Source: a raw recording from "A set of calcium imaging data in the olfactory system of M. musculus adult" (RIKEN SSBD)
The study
Two-photon GCaMP imaging of olfactory sensory neurons and of mitral/tufted cell dendrites in living adult mice under controlled nasal airflow. Trials vary airflow rate, odor, dilution, and periodic versus continuous airflow.

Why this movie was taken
It is one trial of a concentration series in a tracheotomized mouse. The odor is a mixture containing valeraldehyde, 1:2700 (inferred from the file label; proportions unknown; "Bz" in the file name is not explained). GCaMP3 (brighter when calcium rises) is imaged in the olfactory bulb, in mitral/tufted cells (dendrites in glomeruli, inferred). Artificial sniffing runs at one cycle per 0.6 s (inferred). Stimulus times are not recorded; onset near 55 s is inferred from other trials in the series. Both panels show the same 509 x 24 µm strip, 0.66 µm per pixel, enlarged 3x. Top: fluorescence, lightly smoothed. Bottom: dF/F against the 48-53 s mean, 4 µm blur: black no change, red +30%, yellow +80%, white +150% or more, blue -25%, cyan -50%. There are 207 frames, 0.106 s apart, each the mean of 3 scans, covering 48.0-69.8 s of a 73 s recording. No motion or bleaching correction; detector offset not subtracted.

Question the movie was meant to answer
Does fluorescence change along the strip around odor presentation, where, when and in which direction, and does any change follow the sniff cycle?

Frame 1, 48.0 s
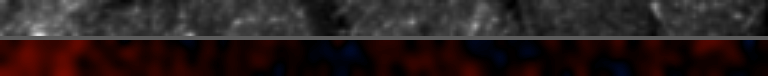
Mitral and tufted cells, the olfactory bulb's output neurons, probably supply most of this signal through dendritic tufts packed into glomeruli. In the mouse, sensory neurons expressing the same odorant receptor converge on a glomerulus and excite these tufts with glutamate, while periglomerular and other local interneurons inhibit them. Calcium enters through glutamate receptors and voltage-gated channels, so GCaMP3 reports dendritic excitation, smoothed by its slow kinetics. Because the trachea is cannulated, a pump rather than breathing draws air through the nose. Airflow alone can drive bulbar activity, partly because many sensory neurons are mechanosensitive (PMC8007577). The trial asks what a dilute valeraldehyde-containing mixture adds to that drive, and whether excitation or suppression follows each 0.6 s cycle.

The tissue is in its presumed pre-odor state. Fine, mottled neuropil forms several patches, probably glomeruli, separated by dark gaps that may be blood vessels or unlabelled cells around glomeruli. Resting calcium is not uniform: the bright outermost neuropil at one end (the far end) averages about 10% above its own 48–53 s mean, while the rest, including the glomerulus at the opposite end (the end glomerulus), lies within a few percent of baseline. That elevation could be a sniff-driven peak, spontaneous activity or slow drift; one frame cannot separate them, and scattered small deviations are probably noise.

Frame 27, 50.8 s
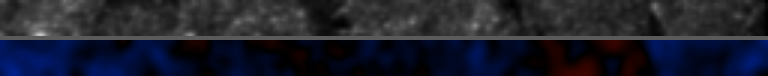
Before the presumed odor onset, the glomerular neuropil is already rising and falling with the pump, probably because each pulse of airflow excites sensory input to mitral and tufted dendrites. The outermost far-end neuropil swings from about 10% above to 10% below its average and back five times by 50.8 s, one cycle per 0.6 s. This regular reversal argues against the slow drift considered earlier and fits airflow drive well.

Other glomeruli follow with smaller swings and their own timing. The inner far-end neuropil (about 6%) and the end glomerulus (about 4%) peak roughly 0.1 s before the outermost neuropil and the large glomerulus left of the patch before the last gap. That patch barely moves, about 2%, and is nearly opposite to them. Sensory and output neurons in other recordings also prefer different sniff phases (PMC7378796), so this probably reflects different input latencies or local inhibition. The tissue shifts sideways by only about 0.1 µm with the pump. One shared movement could not give several regions separate timings, although small focus changes may add to the weakest swings.

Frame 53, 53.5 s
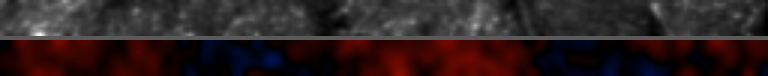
Mitral and tufted dendrites keep their airflow rhythm before the presumed odor onset, with no sustained rise or suppression. The 0.6 s cycle continues at the same strength: about 9% either side of the mean in the outermost neuropil, 6% in the inner far-end neuropil, 3–5% in the end glomerulus and the central ones. The order within each cycle also holds. The inner far-end neuropil and end glomerulus peak first, the outermost neuropil and the larger central glomerulus about 0.1 s later, and the patch before the last gap remains weakly opposed. Such stable timing is expected if each glomerulus has its own latency to the inhaled air.

The end glomerulus also rides slightly high around 51.6–52.1 s, up to about 9%, and returns, perhaps through spontaneous activity. At 53.5 s the larger central glomerulus reaches about 8% above baseline, its highest peak so far, while its central neighbor stays near baseline. The peak arrives on its usual beat, so one stronger airflow-driven volley or spontaneous activity explains it; it does not establish an odor response.

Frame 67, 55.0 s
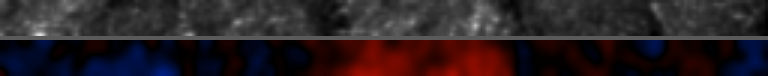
Mitral and tufted dendrites in the larger central glomerulus gain calcium signal at 55.0 s, close to the inferred odor onset. Until then they had kept their airflow rhythm, with small peaks of 3–8% at 53.5, 54.1 and 54.7 s and dips slightly below average between. The new rise, to about 12%, spans the whole glomerulus, stops at the next dark gap, and leaves the other central glomerulus and the end glomerulus at baseline and the far-end neuropil slightly low.

Its timing is more telling than its size: it begins when the airflow rhythm of this glomerulus should be at its lowest, about 0.3 s before the next expected peak. Extra input, most simply from odor-activated sensory neurons, is therefore more likely than another airflow-driven volley, though a single frame this small does not settle it. The far-end neuropil keeps its regular 0.6 s swing up to this moment, so its fall between 53.5 and 53.7 s is part of the pump rhythm.

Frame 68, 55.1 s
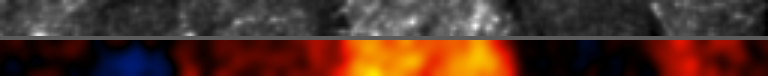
Mitral and tufted dendrites in the larger central glomerulus, which leads the response, now show a rise well beyond their earlier fluctuations, most likely the start of the odor response. Their GCaMP3 signal climbs within 0.1 s from about 12% to 54% above baseline across the glomerulus, and the bead-like processes brighten with it. Such a steep rise suggests many dendrites in these tufts being excited together, probably by a synchronous volley of glutamate from sensory neurons as one pumped inhalation delivers the odor. The 55.0 s rise now looks like its leading edge.

The response is selective: the patch before the last gap stays at baseline, with a sharp border against the active neuropil. That makes whole-field movement an unlikely main cause. The end glomerulus starts about one frame later and reaches about 17%, nearly twice its largest pre-odor peak, so odor input there is already likely. The other central glomerulus is only beginning, at about 10%. The inner far-end neuropil is about 5% low, no more than its earlier swings, so suppression is not shown. One rise cannot yet show sniff locking.

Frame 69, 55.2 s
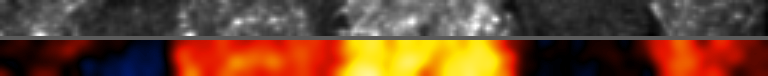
The second central glomerulus now joins the odor response, about 0.1 s behind its leading neighbor and slightly after the end glomerulus. Its mitral and tufted dendrites go from roughly 10% to 38% above baseline, almost uniformly across about 90 µm, one glomerulus's width. Such a jump throughout the tuft suggests shared receptor input rather than calcium spreading in from the neighbor. Meanwhile the leading glomerulus climbs from 54% to about 82%. The lag may reflect receptors less sensitive to this mixture, whose neurons reach firing threshold later in the inhalation; slower dendritic recruitment or stronger local inhibition could also delay it.

The end glomerulus rises to about 30%, more than three times its largest pre-odor peak, so an odor contribution is now very likely. The patch before the last gap stays at baseline, and the inner far-end neuropil bordering the newly active glomerulus remains about 5% low without deepening, so selectivity holds and suppression remains unproven.

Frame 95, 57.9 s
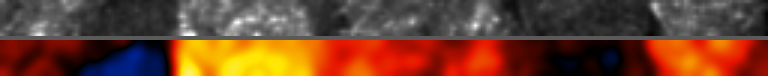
The odor response has split into three time courses, each beating with the pump. The leading glomerulus peaks first, with its mitral and tufted dendrites at about 120% at 55.6 s, then drops to 40% by 56.7 s and gives shrinking peaks of 60% and 50% near 56.9 and 57.5 s. Its neighbor reaches about 135% at 55.8–56.4 s and declines slowly, still peaking near 115% at 57.5 s. That weakens my suggestion that its receptors are less sensitive. Receptor adaptation or stronger periglomerular inhibition could shorten the first response, while slower odor binding or sustained receptor firing could prolong the second.

The end glomerulus reaches about 75%, so airflow alone is now unlikely. The outermost far-end neuropil rises last, to nearly 40% at 56.0 and 56.7 s, then falls back; its pulses come in the troughs of the central glomeruli. The inner far-end neuropil stays 5–10% low and its earlier airflow rhythm nearly disappears. Suppression by lateral inhibition, or withdrawal of its airflow input, is more plausible than a lateral shift, because fine structure in the neighboring glomeruli stays in place. The patch before the last gap stays near baseline.

The central peaks repeat about every 0.6 s, as expected if each inhalation delivers a glutamate volley.

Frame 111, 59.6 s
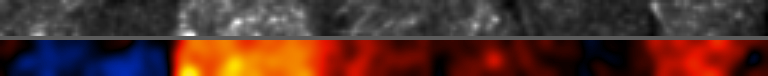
The odor response rises and falls with every pump cycle. Mitral and tufted dendrites in the sustained glomerulus peak at about 105, 99 and 90% near 58.2, 58.8 and 59.3 s, 0.6 s apart, and fall to 61, 56 and 54% between peaks. The leading glomerulus swings in step about 35 ms ahead, with peaks of 35–41% and troughs sinking from 18 to 12%. Each inhalation probably delivers a fresh glutamate volley, with calcium partly clearing before the next; GCaMP3 unbinds calcium fast enough near body temperature, with a half-time near 0.13 s (PMC4630588). The leading peaks fall about 0.15 s earlier in the pump cycle than its airflow peaks did before odor, so odor has changed the timing of its drive as well as its strength. The end glomerulus beats too and declines slowly, to peaks just under 40%.

The outermost far-end neuropil loses its delayed rise and falls to about 10% below baseline, and the inner part is 6–8% low. The inner rhythm is almost absent and the outermost one is weak and still opposite to the central glomeruli. Lateral inhibition, or withdrawal of airflow-driven input, now explains this best; slow focus drift is less likely because the rhythm changes too.

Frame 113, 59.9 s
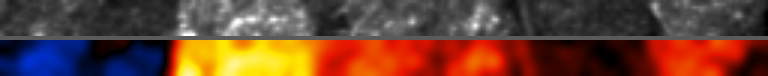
Mitral and tufted dendrites in the active glomeruli are being driven upward again, probably by glutamate from the next odor-laden inhalation. The leading glomerulus starts first: its signal climbs from about 12% to 19% by 59.7 s, while the sustained glomerulus has barely moved from 54% to 58%. One frame later the sustained glomerulus jumps to about 80% and the leading one reaches 33%. This repeats the order seen at odor onset, so the lag probably belongs to the two input pathways. The rise comes about 0.6 s after the 59.3 s peak, as expected for sniff-locked input, and the bead-like dendrites brighten in place, which argues against sideways movement.

The end glomerulus rises with the leading one, from about 23% to 33% by 59.7 s, and the patch before the last gap hardly changes. Both far-end regions stay roughly 5–15% low as the central glomeruli climb. Their depression therefore outlasts a single volley, which fits maintained inhibition or lost airflow input better than a brief inhibition after each volley.

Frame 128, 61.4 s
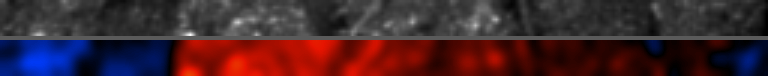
The odor response holds its rhythm for two more cycles and then ends abruptly. In the sustained glomerulus, mitral and tufted dendrites peak at about 87% near 59.9 s and 86% near 60.6 s, almost unchanged, with equal troughs of 47% at 60.3 and 60.9 s. The next volley adds only about 8% near 61.1 s, and the signal then falls to 23% by 61.4 s. A steady response that stops within one or two cycles points to odor leaving the inhaled air more than to gradual receptor adaptation.

The leading glomerulus still answers that last volley in full, rising from 13% to 40% at 61.1 s, slightly more than its two earlier peaks, and then falls to 15%. Its pathway may need less odor than the sustained neighbor's, or fire earlier in the inhalation, before odor is cleared.

The end glomerulus peaks at about 33, 32 and 27% until 61.0 s, then falls to baseline within 0.4 s. That fall starts as the leading glomerulus rises, which argues against a shared focus shift. The outermost far-end neuropil deepens from about 10% to 16% low and the inner part stays about 5–10% low except for a brief return toward baseline at 61.2 s, so suppression has not yet lifted.

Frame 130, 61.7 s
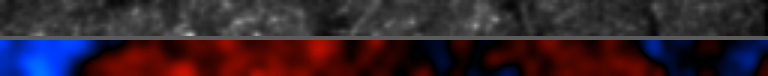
The odor response is nearly over in the leading glomerulus. Its mitral and tufted dendrites fall from about 15% above baseline to 3% by 61.7 s, with some spots slightly below. One pump cycle after the 61.1 s rebound, no comparable rise appears, so the odor-driven glutamate volley is probably weak or absent. The sustained glomerulus falls from about 23% to 12%, and again outlasts its neighbor.

The far-end neuropil splits. Next to the sustained glomerulus, it is about 5% low at 61.5 s, then jumps to about 11% above baseline one frame later. The outermost part instead deepens from 16% to about 23% low. The inner rise comes at the same moment of the pump cycle as its pre-odor peaks, just as the central excitation fades, so release of an airflow-driven input from lateral inhibition is a good explanation. The two far-end regions evidently answer to different glomerular circuits, or the outermost part has its own after-inhibition.

The patch before the last gap is about 8–10% above baseline while the leading glomerulus falls, a small rise that resembles its weak pre-odor opposition. The end glomerulus stays near baseline.

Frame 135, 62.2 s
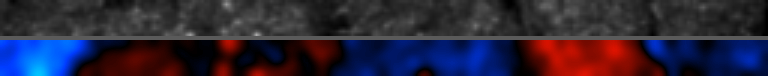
The odor excitation has essentially ended in the central glomeruli, while mitral and tufted dendrites in the previously unresponsive patch before the last gap become active. Their signal climbs from about 8% to 22% at 62.1 s and holds at 20% at 62.2 s, far beyond their earlier swings of a few percent. Because they stayed near baseline during the odor, this is probably a rebound after hidden inhibition or renewed airflow drive. A fine process bordering the leading glomerulus fades meanwhile, but it had brightened during the odor and only returns to its pre-odor contrast, so it is losing its own odor response rather than leaving focus.

The leading glomerulus settles about 10% below baseline without a rebound, and the sustained one falls to near baseline except for bright spots. Receptor adaptation or recurrent inhibition could cause the undershoot, as could slow drift, since the end glomerulus is also 5–10% low.

The inner far-end neuropil reaches about 18% at 61.8 s, returns to baseline by 62.1 s, then starts to rise again. This pulse comes on the beat it kept before odor, so its airflow rhythm, nearly absent during the odor, seems to be returning as central excitation ends. The outermost part deepens to about 30% low.

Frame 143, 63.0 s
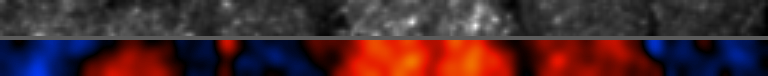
Mitral and tufted dendrites in the leading glomerulus become active again after the odor response has ended. Their signal recovers from about 10% below baseline to 6% above it at 62.4 s, slips back to 3% below at 62.7 s, then climbs to 18% at 62.9 s and 35% at 63.0 s. Bright dendritic points intensify in place. The two rises are about one pump cycle apart, as expected for inhalation-driven input recovering from adaptation or inhibition. The sustained glomerulus stays near or slightly below baseline, so this is not a simple repeat of the odor pattern; residual odor, renewed airflow drive or a spontaneous burst remain possible.

The inner far-end neuropil pulses to 15–20% near 62.3 and 62.9 s, while the patch before the last gap peaks at about 21% near 62.1 and 62.7 s. Their timing differs by over a third of a cycle, which supports distinct sniff phases; a single shared movement would not place them so. The outermost neuropil recovers from about 31% to 11% low in steps that follow the same cycle, and the end glomerulus stays about 5% low.

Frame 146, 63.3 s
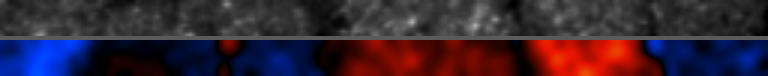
Mitral and tufted dendrites in neighbouring glomeruli are now active in turn. The patch before the last gap climbs from about 17% to 27% above baseline, its strongest signal so far, while the leading glomerulus falls from 35% to about 13% within 0.3 s. The patch's high points near 62.1, 62.7 and 63.3 s are one pump cycle apart, which fits inhalation-driven input at a different sniff phase from its neighbour. In other recordings tufted and mitral cells themselves prefer different phases (PMC7378796), so cell type, receptor latency or inhibition from the neighbour could all set this order. Because this patch barely responded during the odor, renewed airflow drive or rebound from inhibition is more likely than residual odor.

The leading glomerulus's bright points dim in place, so sideways movement is an unlikely cause, and the drop is no faster than GCaMP3 can release calcium. The inner far-end neuropil fades with it, from about 15% to baseline, and the outermost part deepens again from 11% to 20% low. The sustained and end glomeruli stay about 5–7% low, without rebound.

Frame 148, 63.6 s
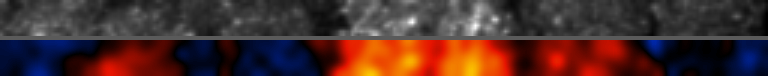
Mitral and tufted dendrites in the leading glomerulus are excited again one pump cycle after their 63.0 s peak, which strengthens the case for inhalation-locked input. Their signal climbs from about 13% to 22% and then 45% above baseline, and the same dendritic points intensify in place. Successive cycles, starting near 62.4, 63.0 and 63.6 s, have grown from 6% to 35% to at least 45%, so the drive, or the tuft's responsiveness, is still increasing. This is several times the pre-odor swings of under 10%, so airflow returning to its earlier effect is not enough. Post-inhibitory gain, residual odor or a change in airflow could explain it.

The patch before the last gap falls from about 27% to 17%, repeating the alternation. The inner far-end neuropil rises with the leading glomerulus, to about 15%. The outermost part recovers from about 20% to 6% low, so its recoveries are cyclic modulation on a lowered baseline. The sustained glomerulus stays slightly low.

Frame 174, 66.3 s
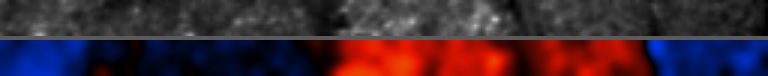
Mitral and tufted dendrites in the leading glomerulus build up a sustained calcium elevation with a peak on every pump cycle. Successive peaks reach about 56, 67, 69, 63 and 52% near 63.7, 64.3, 64.8, 65.5 and 66.0 s; troughs rise from 13% before to 34% at 64.6 s and are back at 28% by 66.3 s. The after-excitation therefore crests near 64.8 s and has begun to wane. Inhalation-driven volleys probably summate on persistent excitation, from lingering odor, receptor after-discharge or reduced inhibition. The peaks now fall close to the moment of the pump cycle they held before odor, about 0.12 s later than during it. Airflow input acting on a more excitable tuft fits this return better than a continuing odor volley, though it does not prove it.

The patch before the last gap opposes this rhythm, with peaks of about 25% until 65.1 s and 19% at 66.3 s. Both far-end regions instead rise with the leading glomerulus, the inner part slightly earlier; the outermost swings between about 15% low and baseline. Those swings are as large as before odor, so no extra focus movement is needed to explain them.

The sustained and end glomeruli stay slightly low, so the late excitation is selective and does not simply repeat the odor response.

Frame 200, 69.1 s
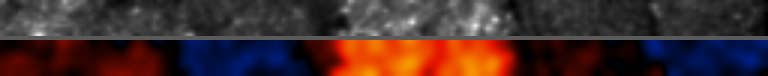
Sniff-locked drive continues in the leading glomerulus, but its after-excitation is subsiding. Its mitral and tufted dendrites peak at about 55, 50, 45, 47 and 45% near 66.6, 67.2, 67.8, 68.4 and 69.0 s, below the 69% crest at 64.8 s, and the troughs sink from 26% to about 20%. Five peaks in a row at 0.6 s spacing, at an unchanged moment of the pump cycle, make locking to the pump clear. The slow decline could reflect a decaying after-discharge in sensory neurons, clearance of residual odor or recovery of local inhibition.

The patch before the last gap opposes this rhythm, and its peaks shrink from about 19% at 66.3 s to 10% at 68.7 s, so its rebound is fading too. The inner far-end neuropil peaks just under 0.1 s ahead of the outermost part in each cycle, the same order as before odor, which fits different input latencies. Both now swing about as strongly as they did before odor, the outermost around a level only a few percent low.

The sustained and end glomeruli stay mostly 5–10% low with little rhythm, perhaps from lasting adaptation, inhibition or drift.

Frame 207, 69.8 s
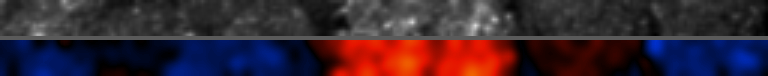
Mitral and tufted dendrites in the leading glomerulus complete another sniff-locked cycle on their raised calcium level. Their signal falls from about 45% to 19% over 0.3 s, climbs to 43% over the next two frames, near 69.6 s, then declines again. A rise faster than the fall fits a synchronous glutamate volley followed by calcium clearance. The 69.8 s state resembles 69.2 s, one pump cycle earlier. The peak is close to the preceding one but about a third below the crest near 64.8 s, so the excitation is ebbing slowly rather than holding at its maximum.

The patch before the last gap does the opposite, reaching only about 6–8% near 69.3 s and baseline at 69.6 s. The outermost far-end neuropil swings from 7% above to 12% below baseline and back, about as it did before odor, so its long-lasting suppression has largely lifted. The inner part begins recovering slightly earlier, as in earlier cycles.

The sustained and end glomeruli stay mostly 5–10% low. The recording therefore ends with selective after-excitation rather than a return to the pre-odor state; without a blank trial, odor aftereffect and altered airflow remain unresolved.

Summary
Mitral and tufted dendrites receive glutamate from sensory neurons in glomeruli, while local interneurons shape their excitation; GCaMP3 reports the resulting calcium. Before odor, neuropil fluctuated by up to about 10% with the 0.6 s pump cycle, each region with its own timing, probably from airflow-driven input.

The leading glomerulus rose from 55.0 s, reached 54% at 55.1 s and about 120% at 55.6 s. The end glomerulus followed within a frame and reached about 75%; the sustained neighbor started about 0.1 s after the leader, reached about 135%, and still peaked near 85% at 60.6 s. All beat with the pump until odor drive stopped abruptly at about 61.1–61.4 s. The patch before the last gap stayed near baseline. The inner far-end neuropil dipped 5–10% and nearly lost its rhythm; the outermost part rose to nearly 40% early, then fell to about 30% low by 62.1 s. Afterward the patch rose to about 27% at 63.3 s, and the leading glomerulus regained cyclic activity, cresting at about 69% near 64.8 s and still peaking near 43% at 69.6 s. Receptor adaptation, inhibition and changing airflow drive are possible causes, but none was measured.

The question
The movie answers it largely. Fluorescence clearly changes near the inferred odor onset: 55.0–55.2 s shows abrupt, regional increases, and 55.6–61.1 s large responses with different durations. Decreases occur in the far-end neuropil: the inner part is low and nearly silent in rhythm through the odor, and the outermost is lowest just after it. Changes do follow a 0.6 s cycle, before, during and after odor. In the leading glomerulus the cycle peaks moved about 0.15 s earlier during odor and then returned close to their former timing. Sideways displacement was too small, about 0.1 µm with the pump, to explain regions peaking at several different phases; small focus changes cannot be excluded for the weakest swings. Pump timing is unrecorded, so inhalation phase is unknown, and one trial cannot separate odor from airflow. Percentages are approximate because detector offset was not subtracted.

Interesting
1. Neighboring glomeruli began about 0.1 s apart, kept a smaller lag of about 35 ms through the odor, and the later one kept a much larger response. At the last volley near 61.1 s only the leader answered fully. Their receptors may differ in binding or adaptation, or their local inhibition may differ. I am confident in the durations and order, less so in the exact lag. Repeated trials, receptor-terminal imaging and local GABA-receptor blockade would test this.

2. The leading glomerulus resumed activity after about 62.4 s, at several times its pre-odor rhythm but close to pre-odor timing, while its sustained neighbor stayed low. This could be airflow drive onto a more excitable tuft, receptor after-discharge, lingering odor or reduced inhibition. The elevation and its slow decline after 64.8 s are clear, the cause uncertain. Blank trials, odor measurement at the nose and longer recordings would help.

3. Some regions that did not respond with excitation were nonetheless affected. The inner far-end neuropil lost most of its airflow rhythm during odor and regained it on the old beat near 61.8 s, and the patch before the last gap, nearly silent during odor, rose afterward in opposition to the leading glomerulus. Lateral inhibition followed by release or rebound would explain both. Confidence is high for the rhythm changes and low for mechanism. Receptor-terminal imaging would show whether the input itself was lost, and blocking local inhibition whether the suppression depends on it.

